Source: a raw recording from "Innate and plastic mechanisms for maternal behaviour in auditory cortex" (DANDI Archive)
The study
The authors image calcium in excitatory or inhibitory neurons of the auditory cortex of female mice while playing pure tones, recorded pup distress calls, or calls morphed to be faster or slower. They ask how much of the cortex's sensitivity to pup calls is innate and how experience with pups and oxytocin shape it.

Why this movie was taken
It is one of many recordings made to compare responses across sounds, animals and stages of co-housing, and was not selected for what it shows. Mouse NV37 (C57BL/6) is a pup-naive virgin female at baseline, before co-housing with a mother and litter. Calls with a changed interval between syllables were played; sound times are not stored, so no change can be tied to a sound. One grey panel shows in vivo two-photon imaging of a calcium indicator (type not recorded) in excitatory neurons; a cell brightens as calcium rises with firing. The clip runs 0 to 59.14 s (232 frames, about 0.26 s apart), from raw frames 119-352 of 420. It has a 3-frame running mean (0.8 s), which blurs fast onsets, slight smoothing, fixed contrast and 1.5-fold enlargement. Motion and bleaching are not corrected. Scale is not recorded; orientation may be rotated or mirrored.

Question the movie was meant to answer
Do excitatory neurons in a pup-naive female change in brightness during the recording, which ones, when, and together or separately?

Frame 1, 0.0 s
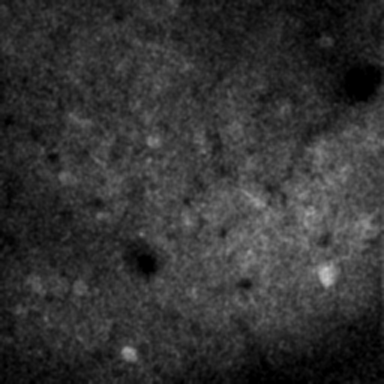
This is the auditory cortex of a living, pup-naive female mouse, where excitatory neurons carry a calcium indicator. When such a neuron fires, voltage-gated channels admit calcium, the indicator binds it and brightens, and pumps and buffers then clear the calcium over roughly a second, so brightness is a slow, indirect trace of spiking. Between the cell bodies lies neuropil, the mesh of dendrites and axons whose pooled calcium gives the diffuse glow. Unlabelled blood vessels leave dark gaps: the large round voids are probably vessels cut across, and the broad shading along one edge may be a vessel lying above. Thalamic and local inputs drive these cells while inhibition keeps their firing sparse; the experiment asks whether calls with altered syllable timing recruit them before any experience with pups.

At this moment the network looks mostly quiet. Most somata barely rise above the neuropil, and only two stand out, one in the brighter neuropil and one near the opposite, lower margin. A single frame cannot say whether these two are firing or simply hold more indicator or a high resting calcium. A thin, straight process, probably a dendrite, crosses the central neuropil; whether it is active will show only if its brightness changes.

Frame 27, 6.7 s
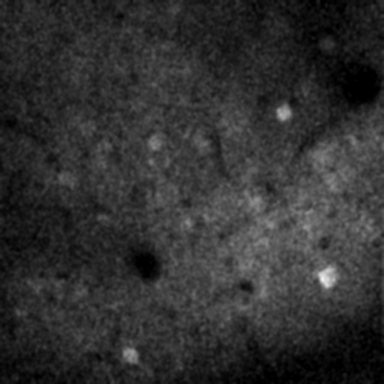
One excitatory neuron, near the large vessel in the upper part of the field, has just fired, probably a short burst of spikes. Its soma was barely distinguishable from the neuropil through 5.6 s and stands out sharply at 6.7 s. Voltage-gated channels would have let calcium in faster than pumps and buffers could remove it. Neighbouring somata and the neuropil do not brighten with it, so this looks like one cell crossing threshold, not a wave of shared input. A change in focus is less likely, because the tissue moved only slightly and nearby cells kept their brightness. Whether a call drove it cannot be known.

The two neurons that were bright at the start stay bright throughout, which favours high indicator content or resting calcium, although sustained firing is possible. The thin process faded within about a second; either its calcium fell or it slipped out of the focal plane.

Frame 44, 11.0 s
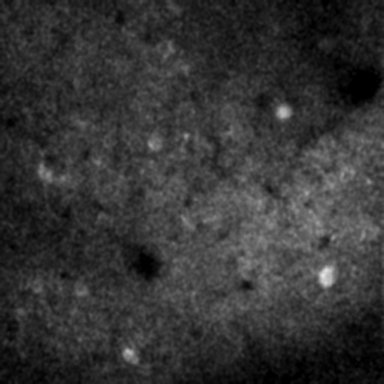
The neuron beside the large vessel has fired twice. Its calcium peaks near 7.2 s and falls by about two thirds of its rise by 9.7 s, halving in roughly 2 s, which is what pumps and buffers should do after one short burst. It then climbs again from about 10.0 s to a second, smaller peak near 10.8 s and is still high at 11.0 s, so a second group of spikes probably interrupted clearance. A focal shift is a weaker explanation, because the lowest bright soma varies by only about a tenth.

From about 10.5 s a small, curved patch brightens near the left margin, beside a dark gap, to about three times its earlier contrast. It could be a soma or dendrite gaining calcium. Fine structures elsewhere and the outline of the brightest soma change a little too, so tissue movement may contribute; how it fades will help decide. A tiny spot in the central neuropil also starts to brighten, perhaps a dendrite or bouton.

The two initially bright neurons stay bright, and nothing here suggests the population firing together.

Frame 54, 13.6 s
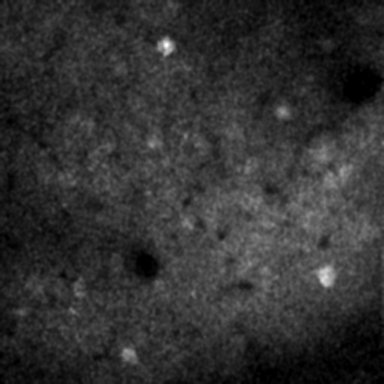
A second excitatory neuron, near the upper margin, has probably begun to fire as the vessel-side neuron's calcium falls. The new cell was a faint outline at 11.0 s; by 11.5 s its soma and a short process, probably a proximal dendrite, stand out, and it brightens further to about 12.8-13.1 s, staying high at 13.6 s. A climb lasting two seconds suggests repeated spikes, each adding calcium before the last is cleared. A focal shift may explain part of the first step, since a process beside the lower bright neuron appears at the same time, but the later rise has no match in the two steadily bright cells.

The vessel-side neuron dims gradually, as expected if its firing stopped and pumps caught up. The spot in the central neuropil, possibly a dendrite or bouton, peaks near 11.8 s and loses half its rise within a second. The curved patch at the left margin fades smoothly over about two seconds, a time course closer to calcium clearance than to a brief jolt of the tissue. The diffuse glow swells by several per cent towards 12 s and sinks back by about 14 s, but even the darkest margin follows it, so this looks like a change in depth or light rather than shared neuropil activity. The neurons still appear to act separately.

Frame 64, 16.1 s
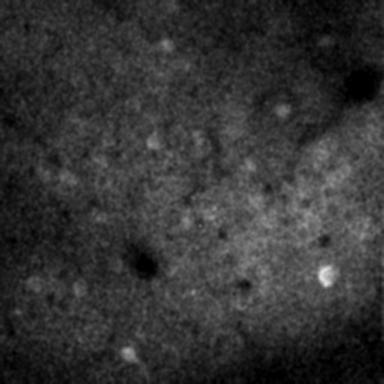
The upper neuron has probably stopped or sharply slowed its firing, and pumps and buffers are now clearing its calcium. Its soma is already dimmer at 14.1-14.3 s, has lost most of its contrast by 14.8 s and is only a weak spot at 16.1 s. This smooth fall over one to two seconds fits the end of a burst, and the two steadily bright neurons do not dim with it. The vessel-side neuron fades only a little further, still above the neuropil.

The tissue probably also shifted slightly in depth. From about 14.8 s a narrow dark gap, perhaps a capillary, appears in the central neuropil, and by 16.1 s several faint round somata are clearer and a thin process shows below the lower bright neuron. The brightest soma now looks like a crescent around a darker interior, possibly its nucleus, which often holds less indicator. These changes therefore need not be firing, and the shift may exaggerate the upper cell's late dimming. No new neuron clearly becomes active.

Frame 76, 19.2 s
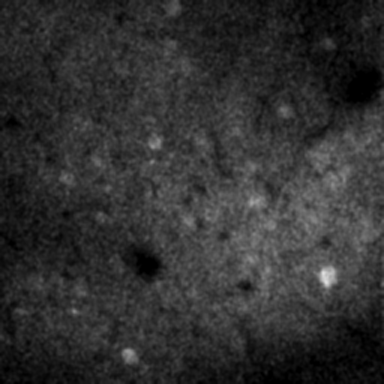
The network stays sparse, with no clear new strong firing, and much of what changes probably reflects tissue moving through a thin optical section. The brightest soma loses its crescent form and looks filled by 17.2 s, the process below the lower bright neuron disappears, and two pale somata near the left margin blur into the neuropil. Changes this scattered, without matching brightening of the cell bodies, fit a small depth shift better than separate calcium events.

The upper neuron that fired around 11-13 s sinks almost to neuropil level by about 17.2 s and does not recover. It continues the same smooth fall that began after 13.6 s, so pumps and buffers returning calcium to rest explain it best. The vessel-side neuron stays weakly above background.

A pale soma close to the large vessel brightens modestly around 17.2-17.7 s and fades within about a second; it may have fired a few spikes or passed through focus. A small patch in the brighter neuropil stands out more at 19.2 s. It was already faintly visible, so it may be a soma beginning a modest calcium rise or one coming into focus. A point in the central neuropil brightens only around 16.6-17.2 s, possibly a dendrite or bouton.

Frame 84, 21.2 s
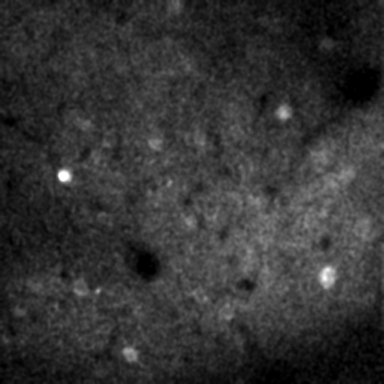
An excitatory neuron toward the left margin has fired strongly, probably a burst. A faint soma lies there at 19.5 s; by 20.0 s it stands out and by 20.2 s it is the brightest cell in the field, staying so through 21.2 s. It saturates the display, so its calcium peak and early decay cannot be read. A thin process above it, possibly its dendrite, shows at 20.0-20.5 s and then fades, perhaps as calcium clears faster from a thin branch, or as it leaves focus. No focal shift elsewhere produces a jump this large.

The vessel-side neuron, which lies between the large vessel and the field's centre and fired at 6.7 and 10.8 s, had sunk nearly to neuropil level around 20.2-20.5 s. It brightens by 21.0 s and further at 21.2 s, so it has begun a new bout about a second after the left neuron, and the two look separate. A soma at the very upper margin roughly doubles its contrast by 20.0 s and fades by 21.0 s, a modest calcium rise or a pass through focus. The tissue is also shifting, since the brightest soma's dark interior returns and a ring-like soma sharpens at lower left.

The patch that stood out at 19.2 s has faded, giving no support for sustained firing.

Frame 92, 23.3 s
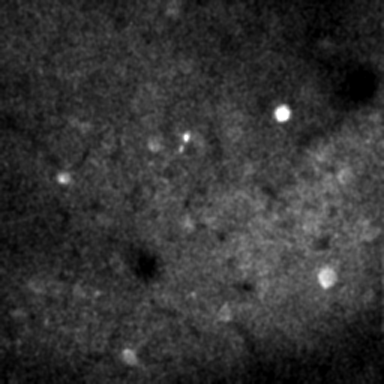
The vessel-side excitatory neuron, between the large vessel and the field's centre, is now firing much harder than in its earlier bursts, as the one toward the left margin recovers. Its soma climbs from 21.2 s to display saturation by about 22.0-22.3 s and stays there through 23.3 s, so calcium entry probably outpaced clearance over many spikes, though saturation hides its peak. The left neuron has been dimming since 21.5 s and has lost much of its brightness by 23.3 s, as expected when a burst ends and pumps catch up. These opposite trends support separate events, and the neuropil shows no broad rise.

Two adjoining puncta above the centre appear faintly at 21.5 s, are bright by 22.0 s and persist; the larger is the spot that flashed near 11.8 s. Much smaller than somata, they are probably dendritic segments or axonal swellings with raised calcium. They rise alongside the firing soma, but no visible process connects them. Another punctum, with a thread-like process, flares near the lower-left somata at about 21.8 s and is fading by 22.3 s, probably a brief calcium rise in a thin branch. Focus also drifts: the brightest lower soma fills in again and the ring-like soma fades, yet such drift would hardly explain the sustained rises.

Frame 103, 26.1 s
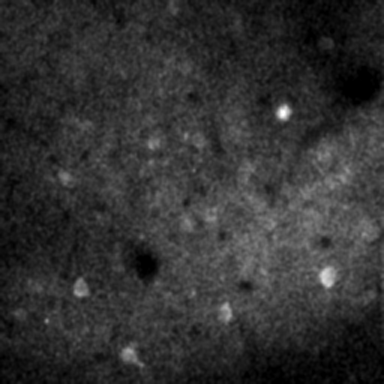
The neuron between the large vessel and the field's centre is probably slowing its firing, and pumps are clearing its calcium: the saturated core of its soma shrinks steadily from about 23 s and the cell is visibly dimmer at 26.1 s. The left neuron continues down to a weak spot. The paired puncta fade sooner, the smaller halving by about 23.8 s and gone by 24.8 s, the larger halving by about 25 s and nearly gone by 25.9 s. Thin processes have a high surface-to-volume ratio and tend to clear calcium faster, though loss of focus could do the same.

Two pear-shaped somata, probably pyramidal neurons, now emerge below. The one left of the steadily bright neuron in the brighter neuropil is faint at 24.6 s, clear with a short upward process by 25.1 s, brightest at 25.6 s and already falling at 26.1 s, suggesting a brief burst. The lower-left one is faint at 25.6 s and clear at 26.1 s. Focus shifted too, since a central ring-like soma and small dark gaps sharpen, and the lower-left cell may be the ring seen around 21 s, so its firing is less certain.

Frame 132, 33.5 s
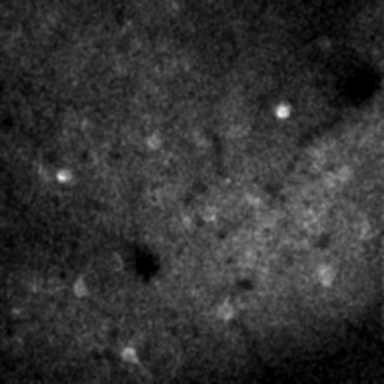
The excitatory neuron toward the left margin has fired again: it is weak through 32.8 s and bright by 33.5 s, so it has probably had a second, smaller burst about 13 s after its first. The neuron between the large vessel and the centre brightens slightly in the same half second, as does the pear-shaped neuron below, so some shared input is possible, although processes sharpen then too and depth may contribute.

The neuron between vessel and centre had already fired anew: it returns to display saturation by 27.4 s and dims from about 28.2 to 32.3 s. The lower-left pyramidal-shaped neuron rises twice, near 27.1 and 28.7 s, and decays over the next few seconds, making real firing likely. Its neighbour to the right is lost in the neuropil by 28 s and returns to about half its earlier height at 31.7 s and again at 33.3 s, probably small bursts.

A ring-like central soma rises about fourfold from 28.7 to 30.0 s and fades by stages. Calcium is the likelier cause, although focus also slipped near 30.0 s. The "steadily bright" neuron in the brighter neuropil has dimmed continuously since about 27 s, while the neuropil around it keeps its brightness, so falling calcium is more likely than defocus. The neuropil shows no broad rise, though two cells overlapped around 27-29 s.

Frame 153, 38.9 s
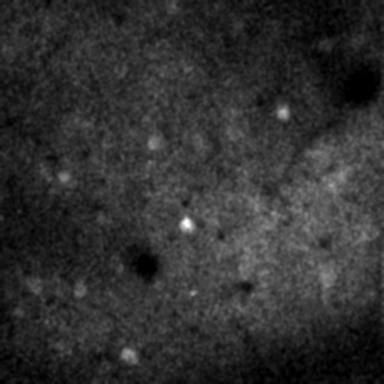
A central excitatory neuron has just fired, probably in a burst. Its soma is only a faint spot through 38.4 s, then reaches display saturation by 38.9 s, while its neighbours and the surrounding neuropil do not brighten. A tiny punctum below it also appears by 38.9 s. It may be a dendritic segment or bouton, but no visible process links the two.

The left neuron's second event peaks at 33.5 s and most of that rise is gone by 34.6 s, but a low plateau lasts to about 37 s, so a few further spikes probably slowed its return to rest. The neuron between the large vessel and the centre dims slowly over several seconds, taking about twice as long to halve as after its first burst, so it probably kept firing at a low rate. The pear-shaped neuron in the lower field brightens again to about 34.6 s and then fades evenly over two seconds, more like calcium clearance than defocus.

At 36.4 s several thin processes appear in scattered places and are gone by 37.1 s, fitting a brief depth shift. A soma near the upper margin and the curved patch at the left margin brighten at the same time but fade more slowly, so modest calcium rises are possible there. The neurons still seem to act mostly separately.

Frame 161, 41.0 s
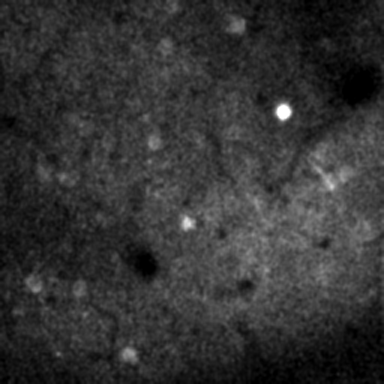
The excitatory neuron between the large vessel and the field's centre has begun another strong bout of firing as the central neuron recovers. Its soma is still dim at 39.2 s, brightens by 39.7 s and saturates the display by 40.7 s, staying there at 41.0 s, so repeated spikes probably drove calcium in faster than pumps removed it. The central neuron instead passes its peak after 39.2 s and loses more than half of its rise by 40.2 s, as after a brief burst. By 41.0 s it has regained nearly half of that loss and is still climbing, so it is probably firing again. The opposite trends up to 40.2 s point to separate firing, without a broad neuropil rise.

A soma near the upper margin, the one that rose weakly at 36.4 s, emerges from about 40.2 s and is clear by 41.0 s. Its contrast grows about fourfold within a second and holds, so a calcium rise is more likely than focus alone. A thin process, probably a dendrite, sharpens in the brighter neuropil; narrow dark gaps, perhaps capillaries, sharpen too, so a depth shift may have revealed it. The tiny punctum below the central neuron is gone by 39.7 s.

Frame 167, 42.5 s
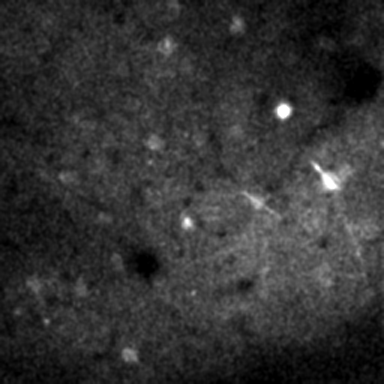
At least two neighbouring excitatory neurons in the brighter neuropil have begun to gain calcium almost together, which could mean that these cells share a drive. The thin process noted at 41.0 s now looks like the dendrite of one of them. It changes little through 41.7 s, then it and its soma brighten sharply by 42.2 s, and the soma reaches display saturation by 42.5 s. A spindle-shaped neuron nearer the centre emerges with processes at both ends by 42.2 s and strengthens by 42.5 s, and a fainter process appears lower in the same region. Common input is possible, but two cells could coincide by chance, and the running mean blurs their order. A depth shift may contribute, since the lower-left somata blur, but it hardly explains the saturation.

The central neuron has fired a second time: it climbs to a peak at about 41.5-41.7 s, nearly as high as its first, and is dimming at 42.5 s. The upper neuron that fired around 12 s also returns, rising from near neuropil level at 40.7 s to a smaller peak near 42.0 s and then falling. The neuron between the large vessel and the centre stays saturated. Several cells are therefore active within two seconds, but their onsets are staggered and the neuropil shows no broad rise.

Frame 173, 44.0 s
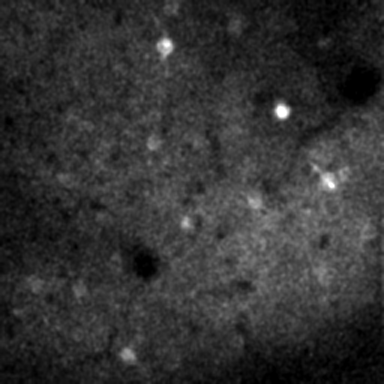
The two neighbouring neurons in the brighter neuropil are losing calcium together, while the upper neuron fires again, more strongly. The neuron with the thick dendrite stays saturated to about 43.0 s, then dims until only part of its soma is intensely bright at 44.0 s, as expected when a burst ends and pumps catch up. Its spindle-shaped neighbour loses both processes by 43.5 s, leaving a dim, rounded soma. Thin branches may clear calcium sooner, but this change of shape, with scattered fine processes vanishing and a faint ring-like soma appearing nearby, also fits a depth shift. The spindle cell's emergence may therefore have been partly focus, which weakens my suggestion of shared drive.

The upper neuron, the same cell that fired around 12 s, dips after its small rise near 42.0 s, recovers slightly to 43.3 s, then brightens steadily to 44.0 s with a short process, probably a dendrite, below it. This peak matches its first burst. The central neuron meanwhile declines smoothly from its second peak, and the soma near the upper margin fades over about a second and a half, both as expected from clearance. The neuron between the large vessel and the centre remains saturated at its core, though the core is shrinking, so its firing may be easing.

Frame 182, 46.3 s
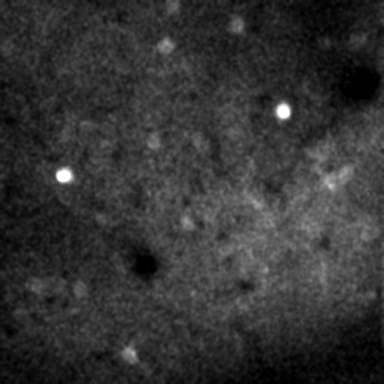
The excitatory neuron toward the left margin has fired strongly again, probably a third burst. Its soma is barely visible through 45.1 s, rises by 45.6 s and saturates the display by 46.1 s, while the surrounding neuropil stays flat. Its three visible events began roughly 13 s apart, which could reflect a repeated input, but three events may be chance and none can be tied to a sound.

The upper neuron's burst has ended: its calcium falls from 44.0 s and its short process fades, leaving a dim soma. The neuron with the thick dendrite also keeps recovering, but its dendrite stays visible to about 45.1 s as the soma dims, so thin branches do not always fade first here, unless focus explains it. The soma near the upper margin that was active around 41 s climbs again from about 45.3 s to more than twice its contrast by 46.3 s, probably a second calcium rise, though a depth shift may help.

The neuron between the large vessel and the centre eases until about 44.8 s, its saturated core shrinking by more than half, and regains most of it by 46.3 s. Further spikes probably began about when the left neuron fired, so these two may have shared an input here, although saturation hides the true size of the change.

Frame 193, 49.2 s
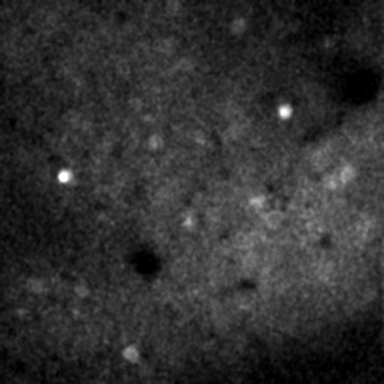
Calcium is now falling in the two brightest neurons. The left neuron stays at display saturation to about 48.1 s, then its saturated core shrinks by 48.6-49.2 s. This third event outlasts its earlier two, so it probably involved more spikes. The neuron between the large vessel and the centre dims over the same period, suggesting that its firing bout, sustained since about 40 s, is tapering. Their declines overlap, but their main onsets were seconds apart, so this need not be coordination.

A small neuron nearer the centre, probably the spindle-shaped one from 42 s, gains calcium again: it is faint at 46.3 s, brightest around 47.4-47.6 s, about as high as in its first event, and weaker by 48.6 s. The neuron with the thick dendrite does not rise with it, which further weakens the idea of a shared drive. Focus may contribute, because the small cell's outline changes and dark gaps sharpen beside it. The soma near the upper margin peaks at about 47.1-47.6 s and falls by half by 48.9 s. This smooth rise and fall, lasting a few seconds, fits a second calcium event better than defocus.

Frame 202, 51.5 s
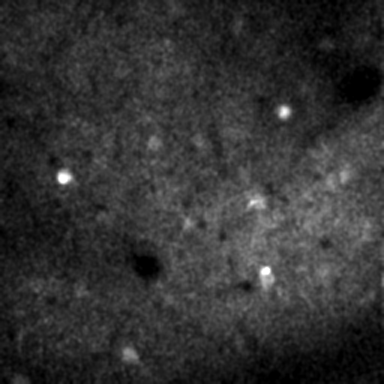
A new excitatory neuron has begun firing low in the brighter neuropil, beside the narrow dark gap. It is only a faint point at 50.7 s, stands out by 51.2 s and reaches display saturation in part by 51.5 s, so a burst of spikes probably let calcium in faster than pumps could remove it. The intense spot caps a dimmer, rounded body, perhaps a soma with the base of a dendrite, though two overlapping structures are possible.

The spindle-shaped neuron above it, toward the centre, fades until about 50.7 s, then brightens into an arched outline by 51.2-51.5 s, its third rise after those near 42.8 and 47.4 s. This near-coincident rise could reflect shared input, but small dark gaps sharpen at the same time, so a depth shift may explain part of the weaker change. It hardly accounts for the saturated spot.

The left neuron no longer keeps declining: after about 50 s its saturated core regains size by 51.5 s, suggesting further spikes. The neuron between the large vessel and the centre falls until about 50.4 s and has begun to climb again by 51.5 s, though it is still dimmer than at 49.2 s. Four cells therefore turn upward within about a second and a half, but the neuropil shows no broad rise, and such overlap can arise by chance when several neurons are active.

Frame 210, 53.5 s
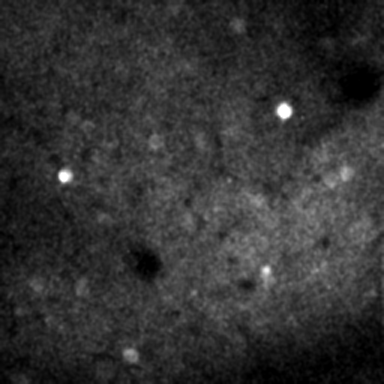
The excitatory neuron between the large vessel and the field's centre has resumed strong firing while the two cells that rose at 51 s recover. Its soma brightens slightly by 52.2 s, more clearly by 52.7 s, and fills the display range by 53.3-53.5 s, so the tapering I described at 49.2 s was a lull between bouts of spiking.

The low neuron beside the narrow dark gap stays partly saturated to about 52.2 s, then dims steadily, as expected when a brief burst ends and pumps clear its calcium. The arched neuron above it fades sooner, from about 52.2 s, and is nearly lost in the neuropil by 53.5 s. Their close timing keeps shared input possible, but focus could account for the weaker cell. The left neuron dims only a little.

Two adjoining somata in the brighter neuropil and one near the upper margin become clearer by 53.3-53.5 s, probably through a small depth shift, though modest calcium rises are possible. The neuropil still shows no broad rise.

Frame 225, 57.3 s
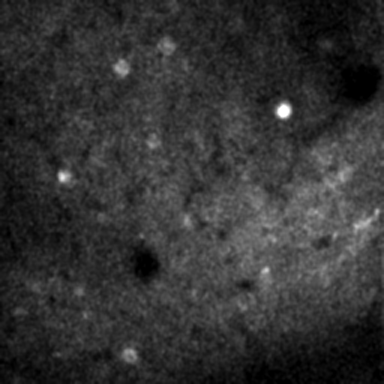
A previously unseen excitatory neuron in the upper left of the field has just fired. Its soma cannot be told from the neuropil through 56.8 s, yet stands out by 57.3 s. Within the same half second, the left neuron nearly doubles its contrast after dimming steadily from 53.5 to 56.8 s, as its calcium was cleared, and a thin process, probably a dendrite, lights up at the far edge of the brighter neuropil. The upper neuron near the upper margin also brightens. It had shown a small separate rise, peaking near 55.0 s, and had largely faded before this one.

Four structures rising so closely could share an input, but the tissue also shifted in depth: the lowest bright soma becomes ring-like and a dark gap beside the process widens. That shift changes the steady reference somata by only about a tenth, so it cannot easily explain the new soma or the left neuron's rise, though it may have exposed the process. Chance overlap remains possible.

The neuron between the large vessel and the centre stays saturated, probably still firing, while the low neuron beside the narrow gap keeps recovering. The neuropil shows no broad rise.

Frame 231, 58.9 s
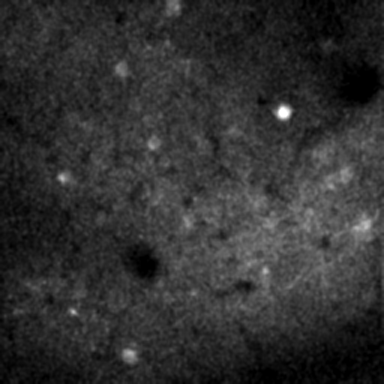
An excitatory neuron at the far edge of the brighter neuropil has fired a brief burst, together with the upper-left neuron. The process I thought focus might explain keeps brightening from 57.3 to about 57.9-58.1 s and thickens into what looks like a tapered soma with a dendrite, while thinner branches beside and below it brighten in step, so a calcium rise is now more likely. The upper-left soma peaks at 57.9 s, and both dim by 58.9 s as clearance overtakes entry. The left neuron peaks near 57.6 s and then resumes dimming, a small event of its own that followed the same time course, while the upper neuron fades from 57.3 s. Their overlap permits shared input, but it is a single coincidence and chance could produce it.

Depth also shifts late: the edge neuron's branches vanish, leaving a rounded patch, as the lowest soma fills in. A soma at the upper margin, which last rose near 20 s, emerges by 58.6-58.9 s, through calcium or focus. A punctum at lower left, perhaps a dendrite or bouton, appears by 57.9 s and peaks near 58.4 s. The neuron between the large vessel and the centre remains saturated at its core, though it has begun to ease. With no broad neuropil rise, activity stays sparse.

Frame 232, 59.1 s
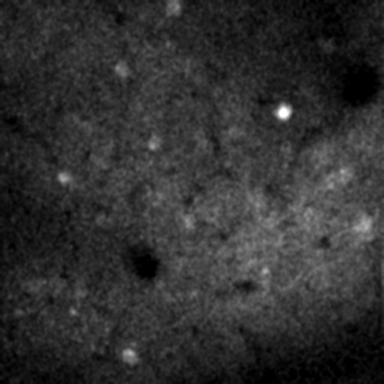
The network starts nothing new in this last quarter second; the latest calcium events simply continue to decay. The neuron at the far edge of the brighter neuropil dims a little further into a diffuse patch, as expected while pumps and buffers clear calcium after a brief burst, although slight defocus would look similar. The lower-left punctum has lost about half of its peak contrast by 59.1 s, through clearance from a tiny compartment or movement out of focus. The upper-left and left neurons barely change, and the neuron between the large vessel and the field's centre stays saturated at its core, so its calcium remains high.

Across the recording, then, a few excitatory neurons in this pup-naive female show clear calcium rises, some brief, some repeated or prolonged. Several cells fire more than once, most rises begin separately, and a few near-coincidences leave local shared input possible. Without sound times, spontaneous firing and responses to calls cannot be told apart.

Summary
Excitatory neurons of the auditory cortex report firing indirectly: spikes open voltage-gated calcium channels, the indicator brightens, and pumps and buffers then restore resting calcium. In this pup-naive female, most neurons stay near neuropil level while a small set fires, several of them repeatedly. The most active is the vessel-side neuron, between the large vessel and the centre: it rises at 6.7 and 10.2 s, then in larger bouts from 21, 27, 39.5 and 51-53 s, the last continuing to the end. The left neuron has strong events near 20 and 46 s, a smaller one at 33.5 s and a small one at 57.3 s. The upper neuron fires at 11-13.6 s and again at 42 and 44 s. A central neuron peaks twice, at 39.2 and 41.5 s; the spindle-shaped neuron rises near 42.8, 47.4 and 51.5 s; and a soma near the upper margin rises near 41.7 and 47.3 s. Two pear-shaped neurons (25.6 and 27 s), a thick-dendrite neuron (42.5 s), a low neuron (51.5 s), and upper-left and edge neurons (57.9 s) fire more briefly. Moderate events mostly halve within about 1-2 s. The diffuse glow wanders by up to about 8%, in dark regions too, so no population-wide event appears.

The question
Yes, excitatory neurons change in brightness, and at least a dozen can be followed. The strongest changes are well timed: the left neuron is faint at 19.2 s and saturated at 20.2 s, and the vessel-side neuron is faint at 20.5 s and saturated at 22.3 s. Steady reference somata vary by only about a tenth, so focus cannot explain rises of several fold, though it clouds small ones. Most onsets are separate. Near-coincident rises at 33.3, 42.5, 45.6, 51.5 and 57.3 s might reflect shared input, but onsets coincide about as often as when each cell's events are shifted in time at random. The complete set of active cells remains uncertain because of motion, saturation and temporal averaging. Without sound times, the movie cannot show whether calls drove any event.

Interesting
1. The left neuron's first three large events begin about 13 s apart, but its small fourth follows after 12 s and may be part of a larger coincidence. In another baseline recording of this field the same neuron is again very active without a 13 s spacing, so a fixed rhythm is unlikely. Sound times would test whether a repeated input is involved.

2. The vessel-side neuron keeps calcium high for many seconds. Slow indicator kinetics alone are unlikely, because its own first event halves in about 2 s; continued firing is favoured, though impaired clearance after heavy firing is possible. It is active in the other recording too, so high activity is probably a lasting trait of this cell. In trained mice, about 5% of layer 2/3 auditory neurons answer a learned sound with prolonged bursts that are largely absent in untrained mice (PMC7459331), but those bursts last only 0.1-0.2 s, so they are not the same thing. Cell-attached recording would show the spikes.

3. The initially bright neuron in the brighter neuropil dims smoothly from about 27 s and is near its surroundings by 41 s, while the neuropil around it and the lowest bright soma stay the same. In the other recording of this field it is dim throughout, whereas the lowest soma is equally bright. Its early brightness was therefore probably raised calcium that ended, not high indicator content, although a local shift remains possible. A calcium-insensitive marker would decide.

